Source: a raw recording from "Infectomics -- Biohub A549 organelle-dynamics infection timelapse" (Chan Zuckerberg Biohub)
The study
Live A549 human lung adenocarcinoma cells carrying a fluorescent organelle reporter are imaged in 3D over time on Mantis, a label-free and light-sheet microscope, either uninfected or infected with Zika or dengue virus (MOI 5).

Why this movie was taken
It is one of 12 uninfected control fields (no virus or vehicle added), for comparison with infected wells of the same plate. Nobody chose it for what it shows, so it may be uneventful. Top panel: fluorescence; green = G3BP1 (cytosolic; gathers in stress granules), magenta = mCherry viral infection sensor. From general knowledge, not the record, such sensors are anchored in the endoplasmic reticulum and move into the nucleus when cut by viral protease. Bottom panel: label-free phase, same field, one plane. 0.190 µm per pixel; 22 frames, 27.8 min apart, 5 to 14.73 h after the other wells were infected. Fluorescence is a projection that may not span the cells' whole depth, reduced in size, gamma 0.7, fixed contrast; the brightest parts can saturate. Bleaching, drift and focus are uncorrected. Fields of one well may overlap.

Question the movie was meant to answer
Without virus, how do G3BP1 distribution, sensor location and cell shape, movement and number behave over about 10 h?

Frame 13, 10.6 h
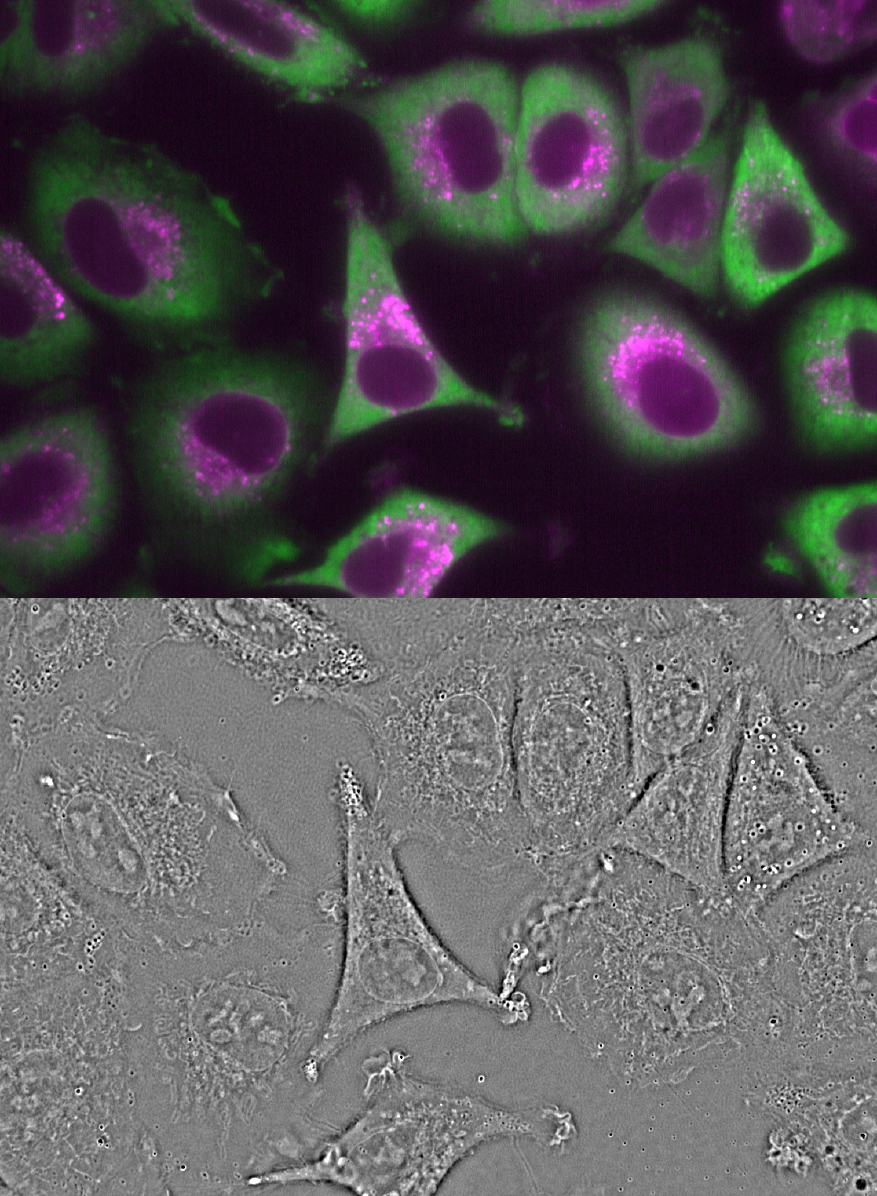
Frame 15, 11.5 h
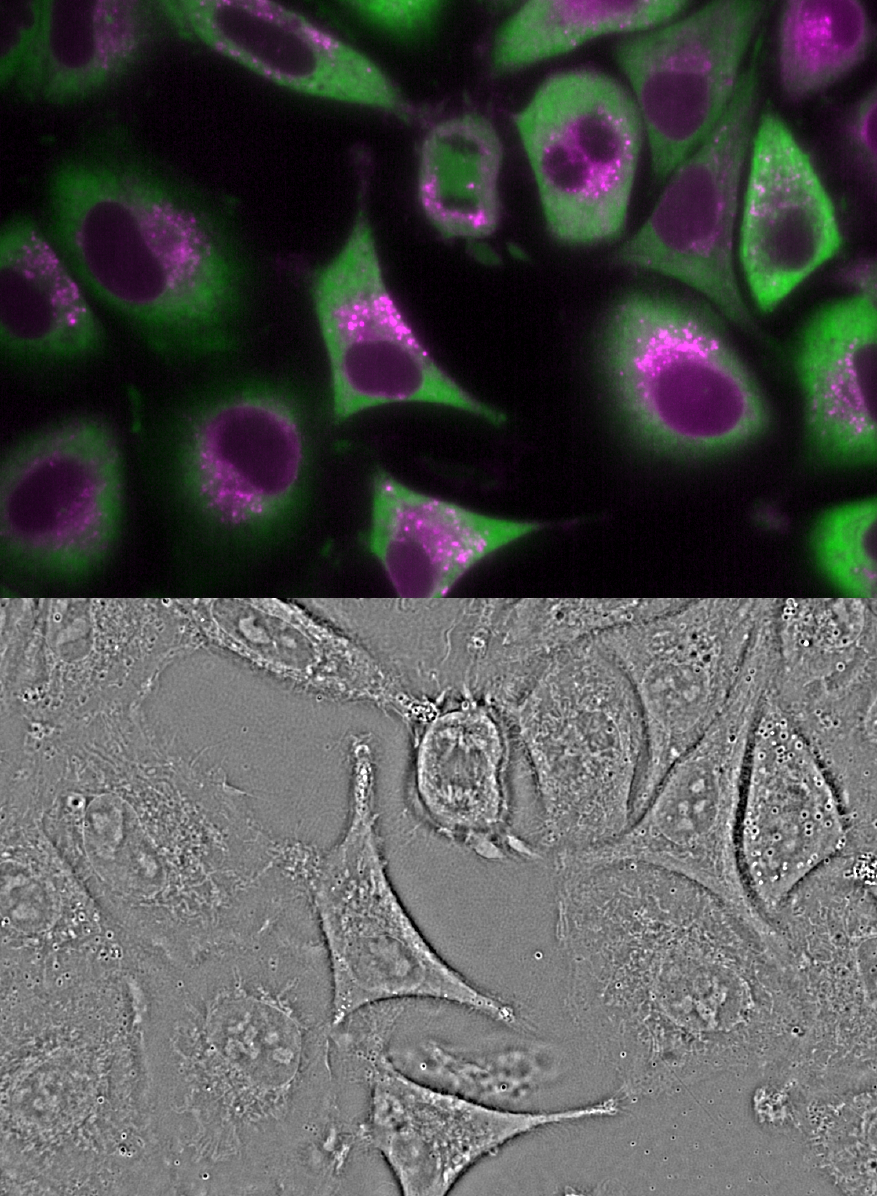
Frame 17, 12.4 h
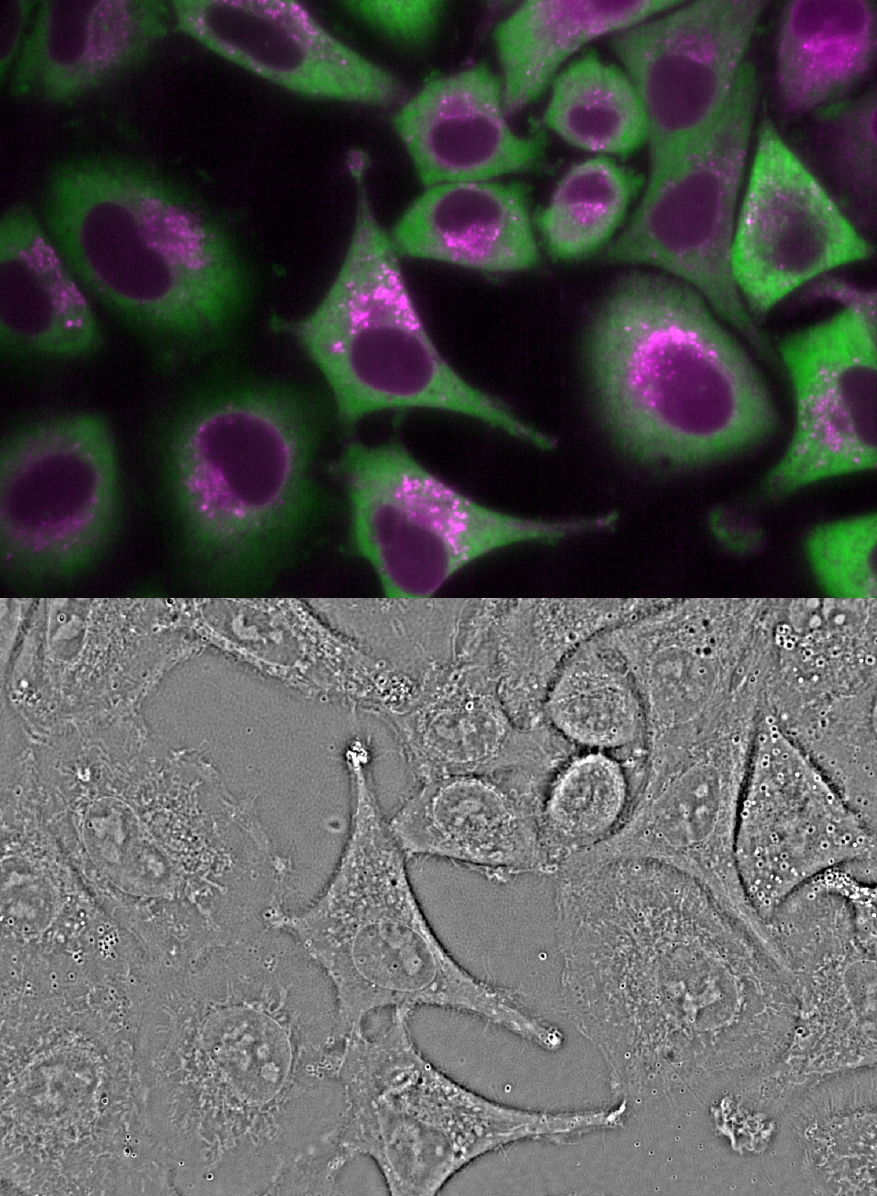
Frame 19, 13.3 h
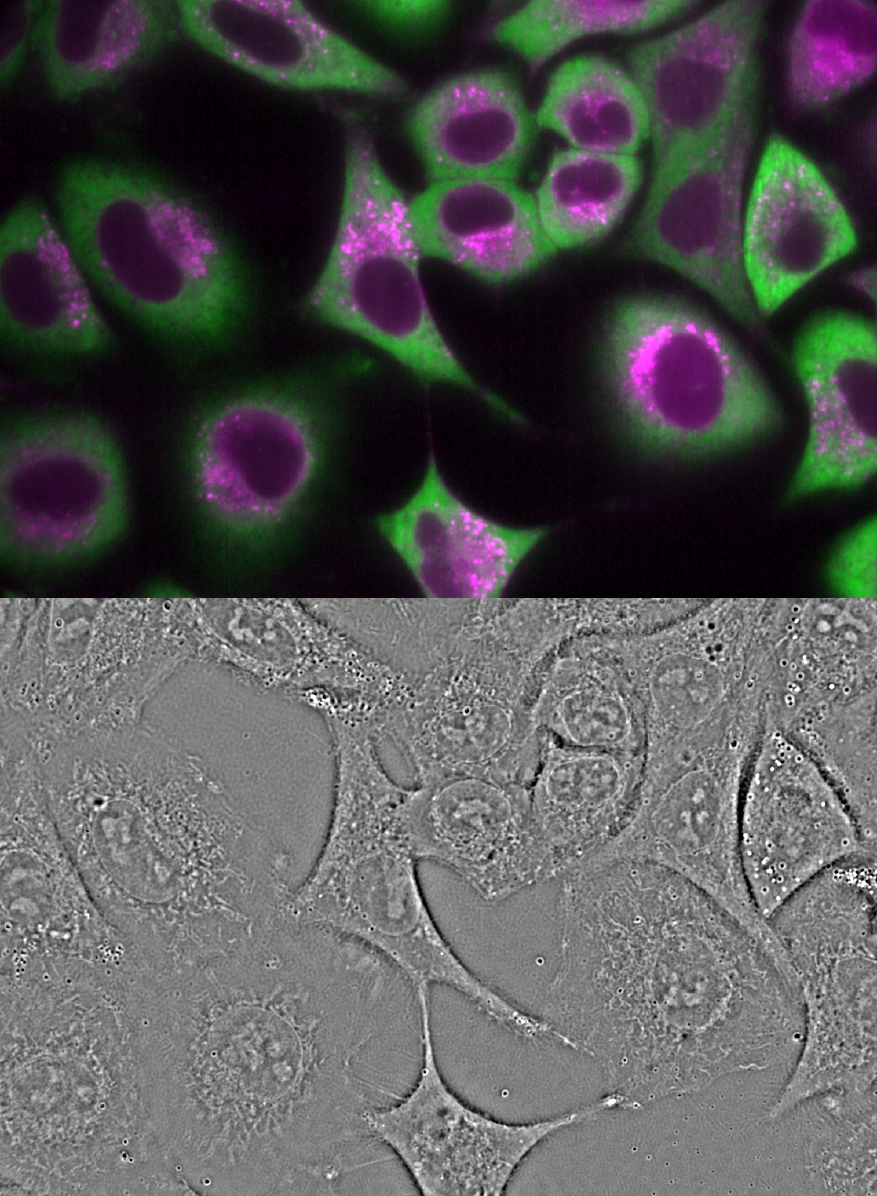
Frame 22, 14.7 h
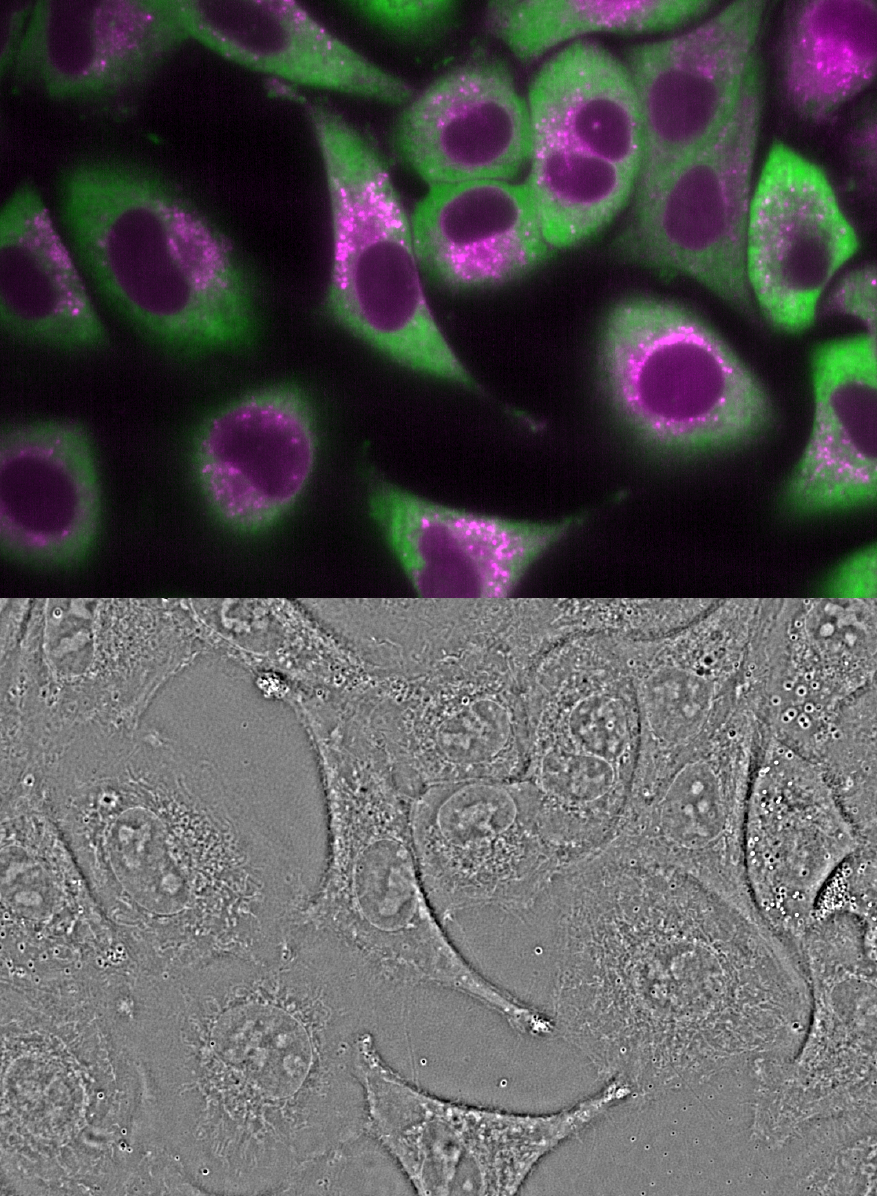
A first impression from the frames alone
Furrow probably regresses about an hour after the daughters separate, leaving a binucleate cell with no virus present. Frames show a rounded mitotic cell at 11.9 h, two bodies with closed nuclei at 12.4 h, and a notch and G3BP1-poor seam still present at 13.3 h. By 13.8 h both are gone, and at 14.7 h two apposed nuclei share one smooth outline and seemingly continuous G3BP1. The first pair, divided half an hour earlier beside it, keeps its seam, so general focus loss does not readily explain the change. Late furrow regression before abscission is a known route to tetraploidy. Whether it is spontaneous, caused by light or caused by reporter load is not known here. Overlap of one daughter on the other remains possible.

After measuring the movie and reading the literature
Two new daughter cells seem to rejoin
In an uninfected lung cancer cell culture, one cell split into two visibly distinct daughters, but within about an hour and a half the gap and visible boundary between them vanished, and the two nuclei appeared to lie in one cell.

Continuity of the cytoplasm could not be tested here: no membrane label, raw stack or bleaching experiment is available. What can be said is what the images show.

One of three dividing uninfected A549 cells in this movie gives daughters that look apart and then look like one cell with two nuclei. A round mitotic cell at 11.9 h becomes two bodies with a dark gap at 12.4 h. A notch and thin seam remain at 13.3 h in both G3BP1 and phase. At 13.8 h the seam is gone, and at 14.7 h one smooth outline holds two touching nuclei.

The strongest dark line beside the nuclei fell from 0.46 and 0.28 to 0.06-0.11 on the right flank, with 0.04-0.12 on the left. Seam-free cytoplasm gives 0.06-0.11; the neighbouring pair kept 0.22-0.40 in the same frames. Sharpness was stable and no frame repeated. Sensor puncta shifted towards the nuclear contact (0.12 to 0.29 of the signal), mainly because the lower cluster left its pole (0.34 to 0.10); the upper pole hardly changed.

Several results weaken this. A third pair also lost its dark line (about 0.4 to 0.09-0.17), although its nuclei stayed apart. The older sisters' true seam was only 0.14-0.26, so the margin is narrow. G3BP1 patches differed by 27% at the last frame, and a connectivity measure went the wrong way but also failed its control. The projection may not span the cells and phase is one plane, so a slanted membrane could be hidden in both.

Regression of the furrow or bridge before abscission is the best reading (about 75%). Closely pressed or overlapping complete daughters remain a real alternative (about 20%); fusion after abscission is less likely. Cause is untested.

No clear repeat was seen in 11 other divisions in four uninfected movies, about 8 with three or more frames of follow-up. Cells already binucleate or multilobed occur in three of the five movies opened, including wells without the sensor, so the end state is not unusual in this culture.

The record has no paper and does not mention it. The nearest paper I opened, PMC5355243, filmed the same kind of regression in human bronchial and mesothelial cells, including 0.92% and 7.19% of untreated divisions. This is one more example of a known error, useful as a reminder that cells with two nuclei on this plate need not be caused by virus.

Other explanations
1. Two complete daughters pressed together or overlapping, membrane tilted or outside the projected depth (about 20%). For: the projection may not span the cell and phase is one plane, so both could miss a slanted membrane; pair 3 loses its line. Against: pair 1 keeps its seam in the same frames, one outline forms, and the lower organelle cluster moves to the contact.
2. Abscission, then true cell-cell fusion (about 4%). For: a gap at frame 17. Against: rim contact at frame 18 allows an uncut bridge; no known fusogen is present. Not tested.
3. Focus loss, saturation or repeated frames (about 1%). Against: a check and pair 1.
Virus: none was added to this well, so infection is not a supported cause.

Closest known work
PMC5355243 (passages opened), the nearest: live imaging of human bronchial HBEC and mesothelial MeT5A cells. Same: cytoplasmic bridges regress and daughters rejoin as binucleate cells, also without treatment (0.92% of HBEC and 7.19% of MeT5A divisions; 28.6% and 30.0% with asbestos). Mean bridge stage before regression in treated cells: 165 (SD 111) and 354 (SD 376) min. Differs: other lines, asbestos as subject, no G3BP1 or sensor. Left as new: only a single A549 example with these two reporters, no new mechanism.
Abstracts only, not opened: PMC4910772 (nanotubes, live binucleation); PMC13147676 (spontaneous binucleate mouse fibroblasts); PMC5192180 (abscission checkpoint); PMC6702736 (furrow regression in detached fibroblasts).

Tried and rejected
Bottleneck connectivity: failed its positive control, pair 1's visible seam. Top/bottom G3BP1 ratio: noisy small patches and sisters start alike; it did not show equalisation. Thresholded nuclear area in frames 21-22: invalid, touching nuclei join. Diffuse sensor/G3BP1 ratio map: did not separate the hypotheses. A failure rate cannot be estimated: few divisions, short follow-up, and B4 fields may overlap.

